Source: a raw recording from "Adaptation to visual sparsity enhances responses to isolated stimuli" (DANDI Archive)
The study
The authors image genetically targeted neurons of the motion-vision pathways in the optic lobe of living, head-fixed Drosophila while the fly views light and dark patterns. They ask how ON (brightening) and OFF (darkening) pathway neurons adapt to stimulus sparsity, that is, whether contrast changes are rare and isolated or dense.

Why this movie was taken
It is one of many recordings across cell types, not chosen for what it shows, and may be uneventful. Tm1 neurons (OFF-pathway medulla cells) express GCaMP6f (brighter = more calcium) in a female, 2-7 days old (w+; R41G07AD UAS-GC6f; R74G01DBD/+). One two-photon plane, 930 nm excitation. Top: fluorescence. Bottom: change from each pixel's clip median (grey none, white brighter, black dimmer). The clip is one minute starting 4.0 min into a 13 min recording: 195 frames, 4 raw frames averaged each, about 0.31 s apart at the stated 13 frames/s (the file also carries a conflicting rate of 3). Background subtracted, smoothed, enlarged 2x; no bleaching correction. Stimulus identity and timing, and scale, are not recorded. Speckle is photon noise; paired black and white edges may be tissue motion; faint stripes may be stray stimulus light. The picture may be rotated or mirrored.

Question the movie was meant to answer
Does calcium in Tm1 neurons change during visual stimulation, and where and when in the field?

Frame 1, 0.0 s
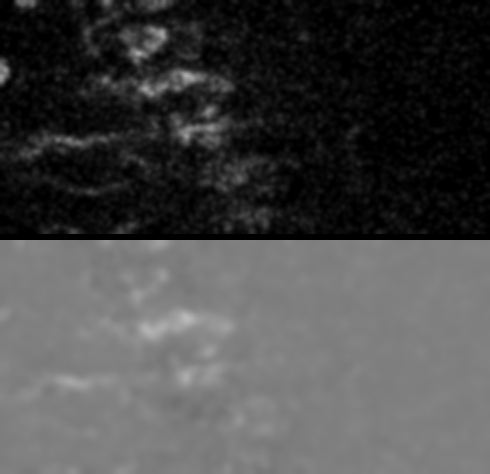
Tm1 neurons carry darkening signals through the fly's optic lobe, one cell per visual column. From other work, each Tm1 receives cholinergic input mainly from the lamina cell L2, arborizes in several medulla layers, and sends an axon to lobula layer 1, where it releases acetylcholine onto T5, the first direction-selective OFF cells. Darkening depolarizes Tm1 and opens voltage-gated calcium channels, so GCaMP6f should brighten in columns viewing a dark change. The experiment asks how sparse or dense contrast alters that response.

Here the plane cuts several arbors, stacked like neighbouring columns, with thin neurites running toward two of them. The round profile at the edge may be a cell body; the layer cannot be fixed without a scale or orientation. The area beyond the arbors has almost no labelled processes.

Calcium is already above the clip median in the two central arbors and in one long neurite, while the more diffuse arbors below are nearer their median. The bright round profile is barely elevated, so bleaching alone, which would scale with brightness, fits poorly. These Tm1 cells are therefore probably caught during a response, perhaps to a dark change in their columns, though a small shift in focus remains possible and one frame gives no time course.

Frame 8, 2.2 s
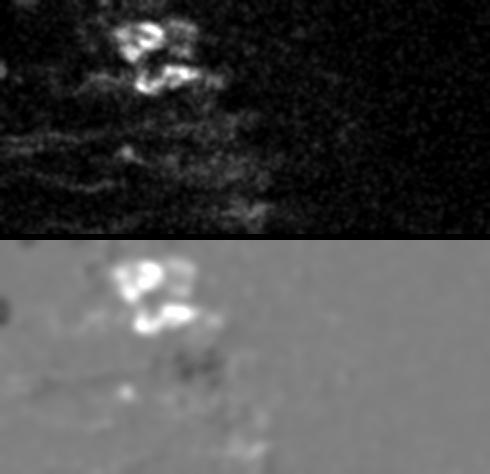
Two neighbouring Tm1 arbors have now taken in a large amount of calcium, one slightly ahead of the other. Both were near or below their median at 1.5 s. The uppermost full arbor then brightened nearly threefold by 1.8 s, and the next one, in its centre, caught up by 2.2 s. A rise this steep, within about one 0.3 s frame, fits L2-driven depolarization opening voltage-gated channels. The lag probably means that darkening reached their two columns in turn, as a moving edge or separate patches would, though unequal drive could also produce it.

An earlier, separate pulse had already come and gone: around 0.9 s the near end of the second arbor reached two to four times its median, as did an arbor partly cut off beyond the uppermost full one, so the second arbor's parts need not respond together.

The third arbor stays below its median. The lowest arbor rises more modestly with the burst, to about 1.7 times its median at 1.8 s, and a small swelling on a neurite lights up. The edge profile has dimmed, so the tissue probably shifted, but a shift alone would hardly brighten two arbors this much nearly in place. Against this rise, the elevation I called a probable response at 0.0 s looks weak.

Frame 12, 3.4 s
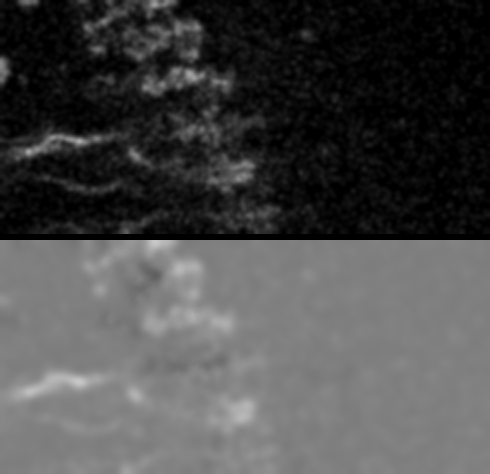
The two Tm1 arbors have cleared most of the calcium they took in, the uppermost full one first. Both peaked near 2.5 s; the upper arbor had fallen steeply by 2.8 s, while its neighbour stayed high until then and dropped by 3.1 s, so the fall repeats the order of the rise. Channels probably closed as L2 drive ended, leaving pumps and exchangers to remove calcium. GCaMP6f's own decay takes a few tenths of a second, so true calcium probably fell faster.

The further arbor, partly cut off beyond the upper one, brightened last in this burst, at 2.5 s, held until 2.8 s, and has since lost about half its signal but is still well above median. This weakens my single moving edge: activation did not run one way along the row, so separate dark patches fit better. The third arbor never joined.

The long neurite's brightening at 3.4 s is less convincing as activity: the edge profile returns and different parts of the upper arbor appear, suggesting a shift in focus. A lower arbor's modest rise, starting at 3.1 s, could be either.

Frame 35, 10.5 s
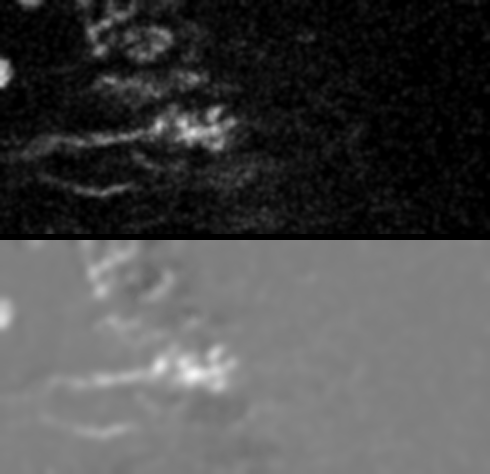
The third Tm1 arbor, silent during the earlier burst, now takes in calcium strongly, so its column has probably just seen darkening. Its earlier silence was therefore not a lack of sensor or an unresponsive cell. Other columns were active in between. A branch beside the uppermost full arbor brightened to about three times its median at 4.9 s, stayed raised and peaked again at 8.0 s, and the lowest arbor rose to more than twice its median at 8.0 to 8.3 s. The second arbor's centre peaked at 8.9 s, as the third began to rise; by 10.5 s the second had faded and the third was brightest.

This order jumps to and fro along the row, and the uppermost full arbor was below its median at 9.2 s, then only briefly and moderately raised at 10.2 s, so local dark patches still fit better than one sweeping edge.

The long neurite joins the third arbor and brightens with it, probably because graded depolarization spreads through the cell and opens calcium channels there too. The edge profile has doubled at the same time, however, so a focus shift may add to the neurite's signal. The lower arbors are near or just below median, which argues against a general gain.

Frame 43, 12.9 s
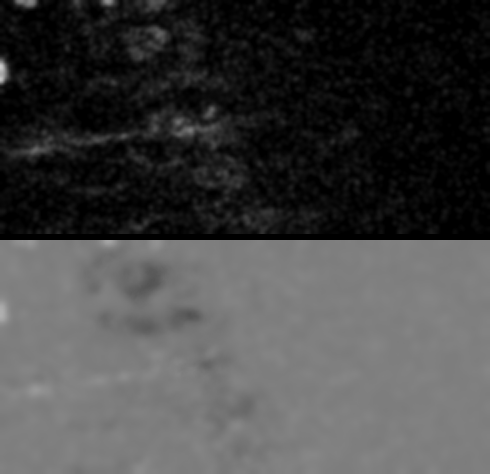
The third Tm1 arbor clears its calcium unevenly, its far branches first and its neurite last. The branches peaked at 10.8 s and were well down by 11.7 s, whereas the swelling where the neurite enters kept rising, to about four times its median at 11.7 s, before fading by 12.9 s. Slower clearance in a thicker process cannot explain a continued rise, so calcium entry probably went on near the entry after it had slackened in the branches. However, the edge profile was also bright from 10.2 to 11.7 s and fell as the swelling did, so a change of focus may account for much of the difference.

The branches lost half their excess in about 0.9 s and reached median only after 2 s, longer than GCaMP6f decay alone should need, so weak drive probably persisted. Branches beside the uppermost core flared separately around 11.1 s.

The uppermost full arbor, the second arbor and the branches flanking the core have lain low since about 12.0 to 12.3 s, the second at roughly 0.4 of its median. Loss of excitatory drive is enough to explain this. Elsewhere, Tm1 terminals gave no calcium response to bright bars (PMC8371135), so hyperpolarization by brightening is less likely; movement out of the plane remains possible.

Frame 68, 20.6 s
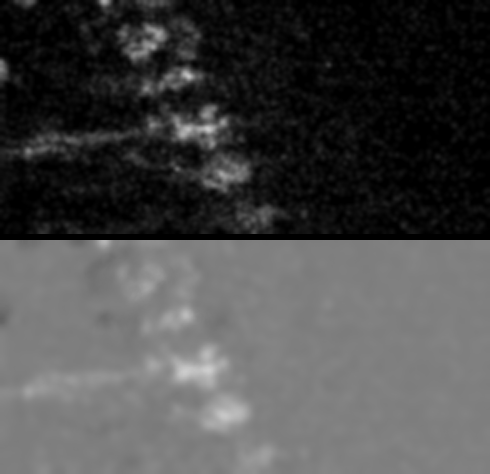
Several neighbouring Tm1 columns are now loaded with calcium together, after an interval in which the uppermost full arbor was active largely alone. That arbor left its low state by 13.5 s, peaked modestly at 13.8 s, rose to more than three times its median at 16.3 s and surged again, less strongly, at 18.8 s, each time falling back within a few frames. Meanwhile the second arbor stayed at about 0.4 to 0.7 of its median for some 8 s, as low as the branches flanking the uppermost core, and the third fell below its median by 18.2 s, so L2 drive was probably local to each column.

The fourth arbor's neurite rose at 19.4 s. The third and fourth arbors then surged together at 20.3 s, and by 20.6 s the centre of the second arbor, though not its ends, had joined, with the third's long neurite. A larger dark region probably covered these columns. The edge profile was bright at 20.3 s and dim at 20.6 s while the third and fourth arbors stayed loaded, so focus can hardly explain the burst.

The second arbor's long, flat low state, from which it could still respond, looks like true resting calcium; an often active arbor rests well below its clip median.

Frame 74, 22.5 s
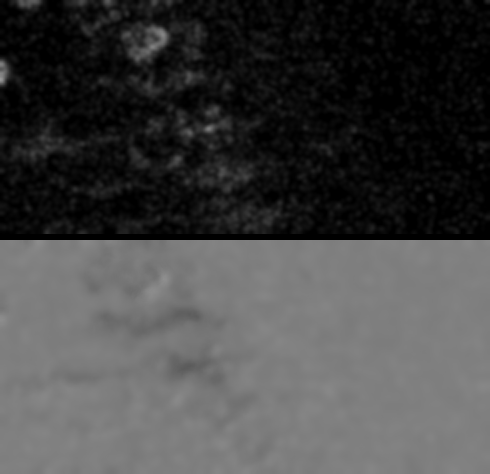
The Tm1 population finishes a shared burst and returns to low calcium, with the uppermost full arbor joining late and staying active longest. That arbor surged within one frame at 20.9 s, as the lowest arbor and the second arbor's centre also peaked, so its exclusion at 20.6 s was a delay. The fourth arbor had already begun to fade and the third was still strong, so activity appeared first in the third and fourth columns and then on either side of them, as an enlarging dark region or separate patches could produce.

The third arbor fell steeply by 21.2 s, while the uppermost decayed in steps until 22.5 s, probably because L2 drive ended at different times in each column. Its rebound at 21.8 s may be movement, since the edge profile brightened during the preceding dip.

The third arbor's entry swelling faded before its branches, the reverse of the order near 11.7 s, so the two parts do not follow one fixed sequence. The second arbor's ends and the branches flanking the uppermost core took no visible part in the burst and remain at about half their median or less; reduced drive to those branches explains this better than focus, because their neighbours stayed responsive.

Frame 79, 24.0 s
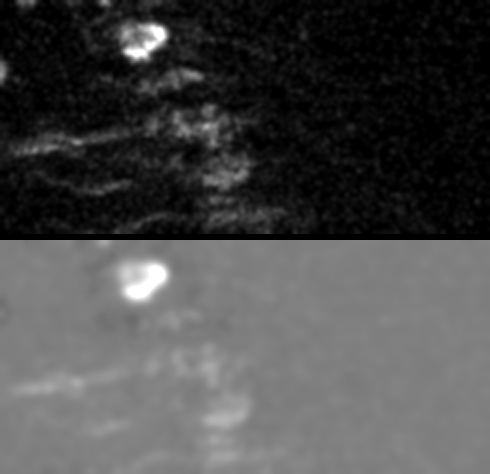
The uppermost full Tm1 arbor takes in calcium strongly again and holds it, so its column has probably seen another darkening. It was just below its median at 22.8 s, began rising at 23.1 s and surged to about three times its median by 23.4 s. It has stayed high for about 0.6 s, whereas near 3 s it lost most of its signal in about that time, so L2 drive has probably continued or repeated rather than ending as a brief pulse.

The third and fourth arbors follow only at 24.0 s, and more weakly, again as separate patches or uneven drive would produce.

The long neurite is harder to read: it brightens at 23.4 s, before most of the third arbor, weakens at 23.7 s and recovers. Part of the second arbor flickers in step while the edge profile is dimmed, so movement probably contributes. Thin neurites becoming visible lower down could also reflect either calcium entry or a focus shift. Neither readily explains away the uppermost arbor's much larger surge.

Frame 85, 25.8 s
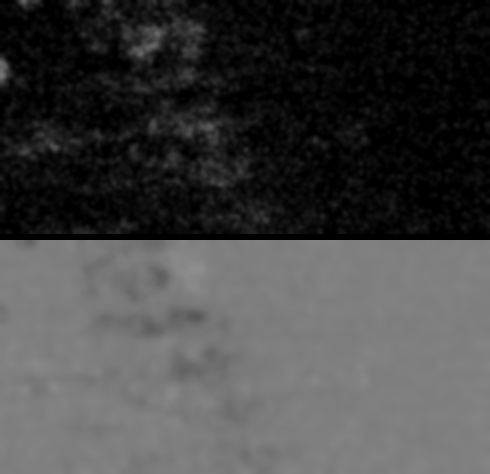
The uppermost full Tm1 arbor gives up its calcium over about 1.5 s, while the fourth takes in a further pulse before it too recovers. The uppermost declined through 24.6 s, rebounded at 24.9 s and was nearly at its median by 25.5 s. This drawn-out decline supports continued or repeated L2 drive, as I proposed at 24.0 s.

The fourth arbor reached about 2.5 times its median at 24.9 s, well above its 24.0 s level, and a swelling on its neurite doubled with it. The edge profile stayed near its median, so calcium probably entered both after renewed darkening in that column. The uppermost arbor's rebound and a small rise in the second arbor's centre fall in the same frame, so they may share that input, though brief movement cannot be excluded. The third arbor barely responded.

By 25.8 s all the arbors lie near or below their medians, with fine branches faint everywhere. The ends of the second arbor and the branches flanking the uppermost core have now been low for about 13 s while their neighbours fired repeatedly, so this is a lasting lack of calcium entry in particular processes rather than a momentary loss of focus. Whether their columns saw little darkening or had adapted cannot be told.

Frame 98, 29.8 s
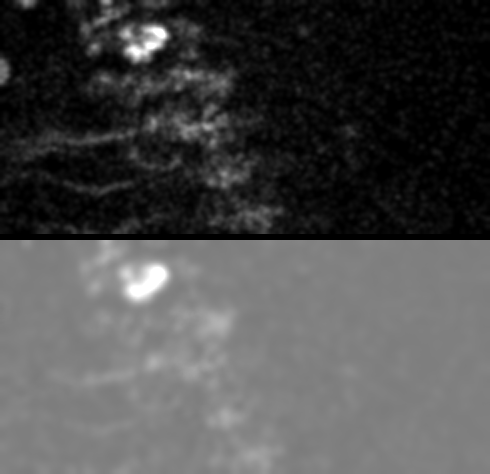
The uppermost full Tm1 arbor takes in a large calcium load after several quiet seconds, so L2 has probably just signalled a new darkening in its column. Its core was still below median at 29.2 s, rising at 29.5 s and nearly three times its median by 29.8 s. The other arbors and the neurites rise more modestly and together as fine processes sharpen, which a return to focus could partly explain; the edge profile stays near its median, so such a shift can hardly account for the core's surge.

Before this, processes that had been low since about 12 s came back. Branches on both sides of the uppermost core brightened from 27.4 to 27.7 s while the core itself stayed below median, and the second arbor climbed back to about its median by 28.0 s. The core and the third arbor had kept responding throughout those 15 s, so drive or excitability was probably lost and regained in particular cells. The flanking branches therefore probably belong to another Tm1 cell than the core.

The third arbor surged to about twice its median at 28.0 s and was back near it by 29.2 s, a separate response in its own column.

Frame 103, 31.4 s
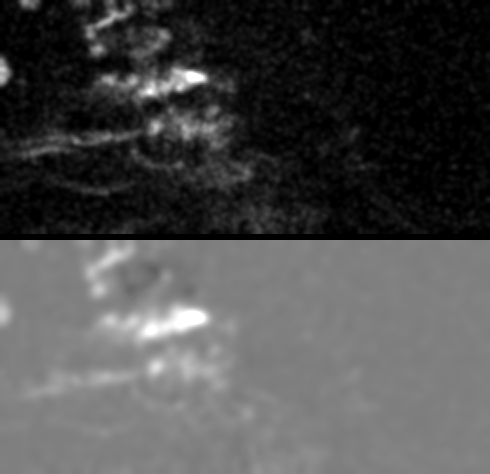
Activity passes between neighbouring Tm1 columns: the uppermost full arbor clears its calcium while the second arbor loads up. At 30.5 s nearly every labelled process was raised at once, most of them to about twice their median and the fourth and lowest arbors to two and a half times, the broadest activity so far, so a large dark region probably covered the row. The uppermost core then fell to near its median by 31.1 to 31.4 s. L2 drive there probably ended after 30.5 s. The second arbor rose at 30.2 s, slipped back at 30.8 s, then surged at 31.1 s and is strongest now, in its centre more than its ends, consistent with renewed darkening in its own column.

The fourth arbor has faded. It and the uppermost core led, and the second arbor's main surge came about 0.9 s later, again favouring separate patches over one sweeping edge.

Branches on one side of the uppermost core are bright as the core empties, but they were also bright with it at 30.5 s, while those on the other side are now below median. The three therefore vary separately, which strengthens the idea of different cells. The edge profile also brightens, so a focus shift may contribute to the rise in the third arbor's neurite.

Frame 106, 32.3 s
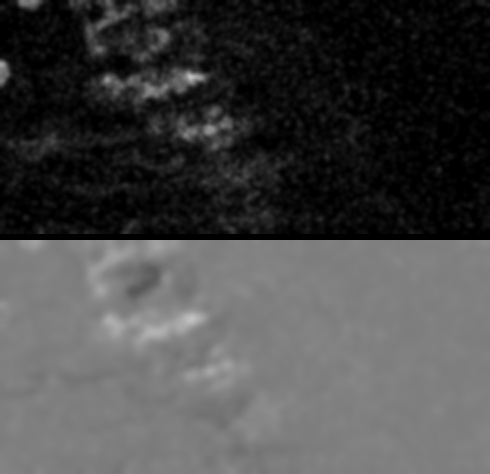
The third Tm1 arbor takes in a brief calcium pulse while the second is still unloading, then both decline. The third's far branches surged at 31.7 s, as the entry swelling held steady. Its modest rise at 31.4 s was therefore probably the start of a real response, triggered by darkening in its column slightly after the second's.

The third lost about two thirds of its excess by 32.0 s, whereas the second declined over about 0.9 s and remains modestly elevated. L2 drive probably stopped sooner in the third column, leaving calcium clearance and GCaMP6f decay to shape its fall.

The long neurite faded while the third arbor surged, although the edge profile stayed bright until after 31.7 s. Spread of depolarization from the branches, which I proposed at 10.5 s, therefore cannot alone explain the neurite's signal, and a focus shift is not an obvious cause of this fade. The neurite may belong partly to another cell.

The branches on one side of the uppermost core peaked near 31.7 s at more than three times their median and faded by 32.3 s, while the core stayed close to its median and the branches on the opposite side stayed below theirs, again suggesting separate cells.

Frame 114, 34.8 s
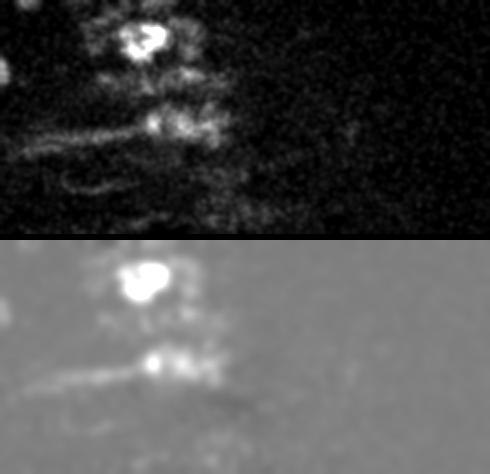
The uppermost full Tm1 arbor and the third arbor load with calcium almost together, probably because a new dark change reached both columns. At 34.5 s several processes had already risen, the second arbor's far end and the lower neurites to more than twice their median, with fine processes sharpening, so a return to focus may contribute. By 34.8 s the uppermost core had surged to nearly four times its median from less than half of it at 33.8 s, far more than its neighbours.

In the third arbor, the far branches had made about half of their rise by 34.5 s, but the entry swelling and long neurite brightened mainly at 34.8 s. This could be depolarization spreading into the neurite, although the edge profile brightened in the same frame. The neurite had also brightened alone at 32.9 s while the arbor was below median, so a second process may run alongside it.

Earlier, the second arbor's near end brightened on its own at 32.6 s, to about three times its median, and at 33.5 s only its centre flared, for about one frame. Calcium probably entered separately in the two parts, so this "arbor" may contain branches of two cells.

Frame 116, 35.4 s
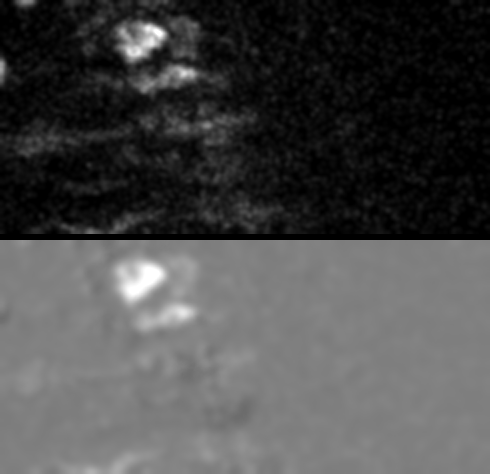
The third Tm1 arbor unloads its calcium quickly while the uppermost full arbor stays loaded, so L2 drive probably ended in one column but lasted longer in the other. By 35.1 s the third had lost much of its signal, and by 35.4 s it was close to its median. The uppermost core fell from its peak by 35.1 s, then held well above median instead of continuing down, as continued or repeated drive would produce.

The second arbor now takes in calcium, concentrated in its central branches. It was only slightly raised at 35.1 s, so darkening probably reached its column after its two neighbours', again against a single sweep along the row.

The long neurite faded with the third arbor, slightly supporting the idea that they belong to one cell. However, at 35.4 s the edge profile dims, processes are displaced and a lower neurite appears, so movement probably exaggerates the neurite's loss and may add to the second arbor's rise.

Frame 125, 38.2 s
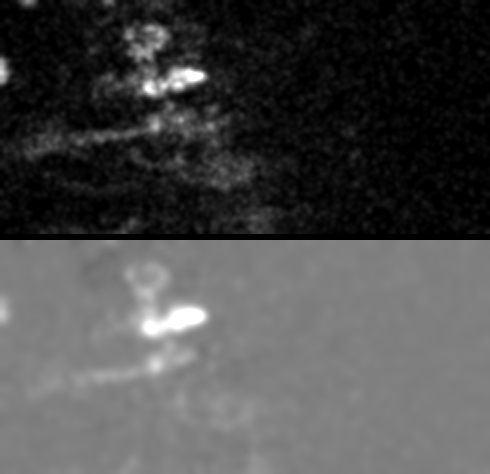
The second Tm1 arbor takes in a large load in its centre alone, surging to nearly four times its median from about half of it at 37.5 s, while its two ends stay close to theirs. Renewed darkening in one column has probably driven L2 input to those central branches. The edge profile is bright, but the arbor's own ends and the uppermost full arbor rise only modestly, so a focus shift can hardly explain the surge. Such a sharp boundary inside one "arbor" suggests that its ends belong to other cells.

Before this, the second arbor's centre and the third arbor shared a burst at 35.7 s. Calcium filled the third's branches barely a second after its previous pulse, so the cell could respond again quickly. Both had faded considerably by 36.3 s, and most arbors were near their medians by 36.9 s. The uppermost dropped by 36.0 s and was strong again at 36.3 s, through either repeated drive or movement.

The third's long neurite stayed faint during that burst, when the edge profile was near its median, yet the neurite and entry swelling brightened from 37.8 s, with the edge profile, while the far branches rose less. They may belong partly to another process, or come into focus when the plane shifts.

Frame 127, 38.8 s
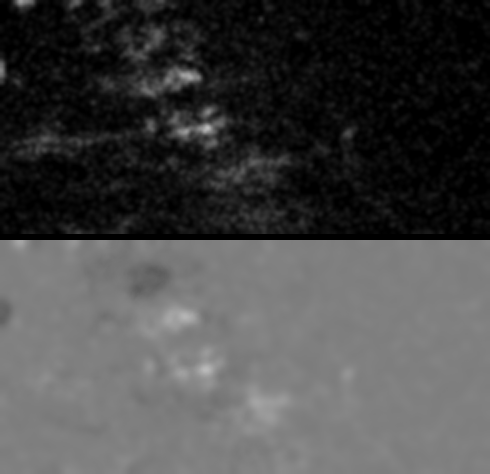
The second Tm1 arbor is already clearing the large calcium load it took in at 38.2 s, probably because L2 drive was brief. It lost much of its signal by 38.5 s, while the edge profile was still above its median, and only a modest elevation remains at 38.8 s, confined to its centre. That early fall is close to what GCaMP6f decay allows once calcium entry stops.

The third arbor's far branches brightened modestly as the second fell, and they stay raised, so weak darkening may have reached that column slightly later. Its entry swelling and long neurite faded meanwhile, again arguing against simple spread of depolarization from branches to neurite, although they dimmed as the edge profile did.

By 38.8 s the plane has probably shifted: the edge profile falls below its median and a faint process appears in the sparse area beyond the arbors. The fourth arbor's slight rise and the uppermost core's drop below median are therefore weak evidence for changed drive.

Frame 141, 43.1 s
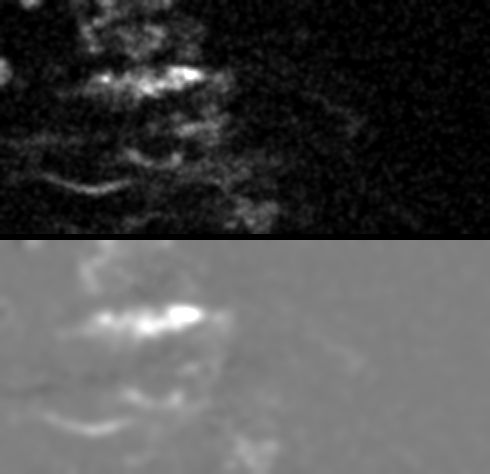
The second Tm1 arbor is loaded with calcium along its whole length at 43.1 s, having been below median at 42.5 s, so renewed darkening has probably driven L2 input here. Its centre surged first, at 42.8 s, and its near end doubled one frame later, joining it at more than three times median, with the far end lower. The edge profile is near its median and the uppermost core changes little, so a focus shift can hardly explain this.

Before that, activity visited other columns in turn. After a lull at 39.4 s, the lowest arbor tripled at 40.0 s, and with it mainly the near end of the second; at 38.8 s only its centre had been raised, so the second "arbor" probably contains branches of more than one cell. By 41.5 s branches on both sides of the uppermost core had surged to four or five times their median while the core stayed at its own. This is the clearest sign yet that they belong to at least one other cell. The third arbor then doubled at 41.8 to 42.2 s, as those branches began to fade.

Two curved neurites below now brighten while the third's long neurite dims and the fourth arbor barely responds. Processes swapping in and out of focus may explain this as well as calcium entry.

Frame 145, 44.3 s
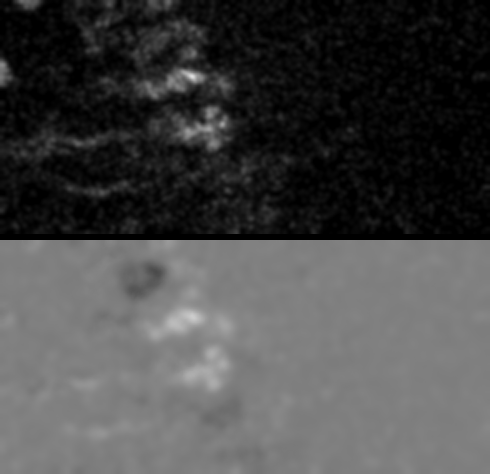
The second Tm1 arbor unloads from its near end first, while the third takes in a later, smaller calcium load. The second's near end had lost more than half of its excess by 43.7 s and was at median by 44.0 s, yet its centre stayed very bright through 44.0 s and is still raised, as is its far end. This split strengthens the idea that the arbor contains branches of different cells, with L2 drive probably lasting longer at the centre and far end.

The third arbor was below median at 43.4 and 43.7 s, rose at 44.0 s and is now clearly raised, so darkening probably reached its column about a second after the second's. Its long neurite recovers at the same time, consistent with one depolarizing cell, but the curved neurites below have faded, so a focus change could also contribute.

The branches flanking the uppermost core flared again at 43.4 s, to about three times their median, after their earlier surge had ebbed. One side peaked then and was back near median by 44.3 s; the other peaked at 43.7 s and stayed bright until 44.0 s. They may therefore belong to two cells rather than one. The core sank below median, through reduced drive or movement out of the plane.

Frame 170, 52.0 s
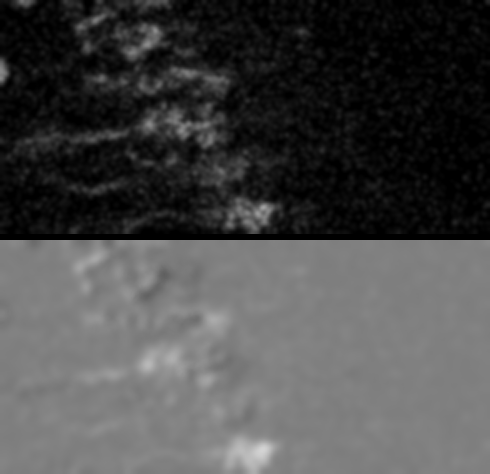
The lowest Tm1 arbor takes in a strong calcium load at 52.0 s, having been near its median at 51.7 s, so darkening has probably reached its column. A thin neurite leading toward it appears too, but others sharpen as well, so focus may contribute there.

Earlier, the branches flanking the uppermost core took turns: one side was bright at 45.5 to 45.8 s, the opposite side at 46.8 s, and the first again at 48.0 s. This supports the idea that they belong to two separately driven cells. The third arbor nearly doubled at 46.2 to 46.5 s, the uppermost core rose at 47.4 to 47.7 s, and the second and third arbors loaded together at 48.0 to 48.3 s. By 49.2 s every arbor and neurite had fallen to about 0.3 to 0.6 of its median, the lowest shared level of the clip so far, probably because L2 drive lapsed across all these columns, although a general loss of focus could add to it.

The third arbor's far branches dominated at 48.3 s, but its entry swelling leads from 50.2 s onward, with the long neurite. It too may contain two cells. The swelling's peak at 51.1 s came with a bright edge profile, but it is still twice its median now that the profile is not, so focus does not explain all of it. The core rose briefly at 51.7 s.

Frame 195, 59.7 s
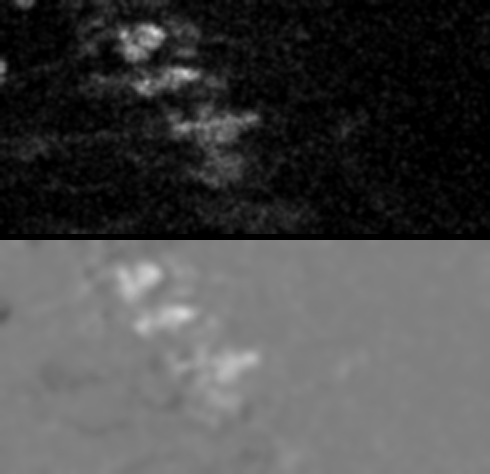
Several Tm1 columns end the minute loaded with calcium together: the uppermost core, the second arbor's centre and the third's far branches are high, and the fourth is modestly raised. The core was below median one frame earlier, so its column's darkening was probably very recent. The edge profile is dim, as it was during quite different patterns at 56.0 and 57.2 s, so a focus shift alone is unlikely.

Before this, the lowest arbor had largely cleared by 53.2 s. The second arbor's two ends brightened at 54.5 s with the uppermost core, but by 56.0 s only its centre was strong. The near end, centre and far end each vary as a unit and largely apart from one another, probably because they belong to three cells.

At 57.2 s the fourth arbor's neurite and its swelling tripled and adjoining branches lit up, consistent with depolarization through one cell; the fourth arbor itself peaked a second later. At 57.8 to 58.2 s it joined the third arbor in a shared burst, each reaching about twice its median, with the second's centre, the branches beside the core and the third's entry swelling also raised; most were near median again by 58.5 s. The third's long neurite, however, is now below median while its far branches are loaded, so the two do not always act together.

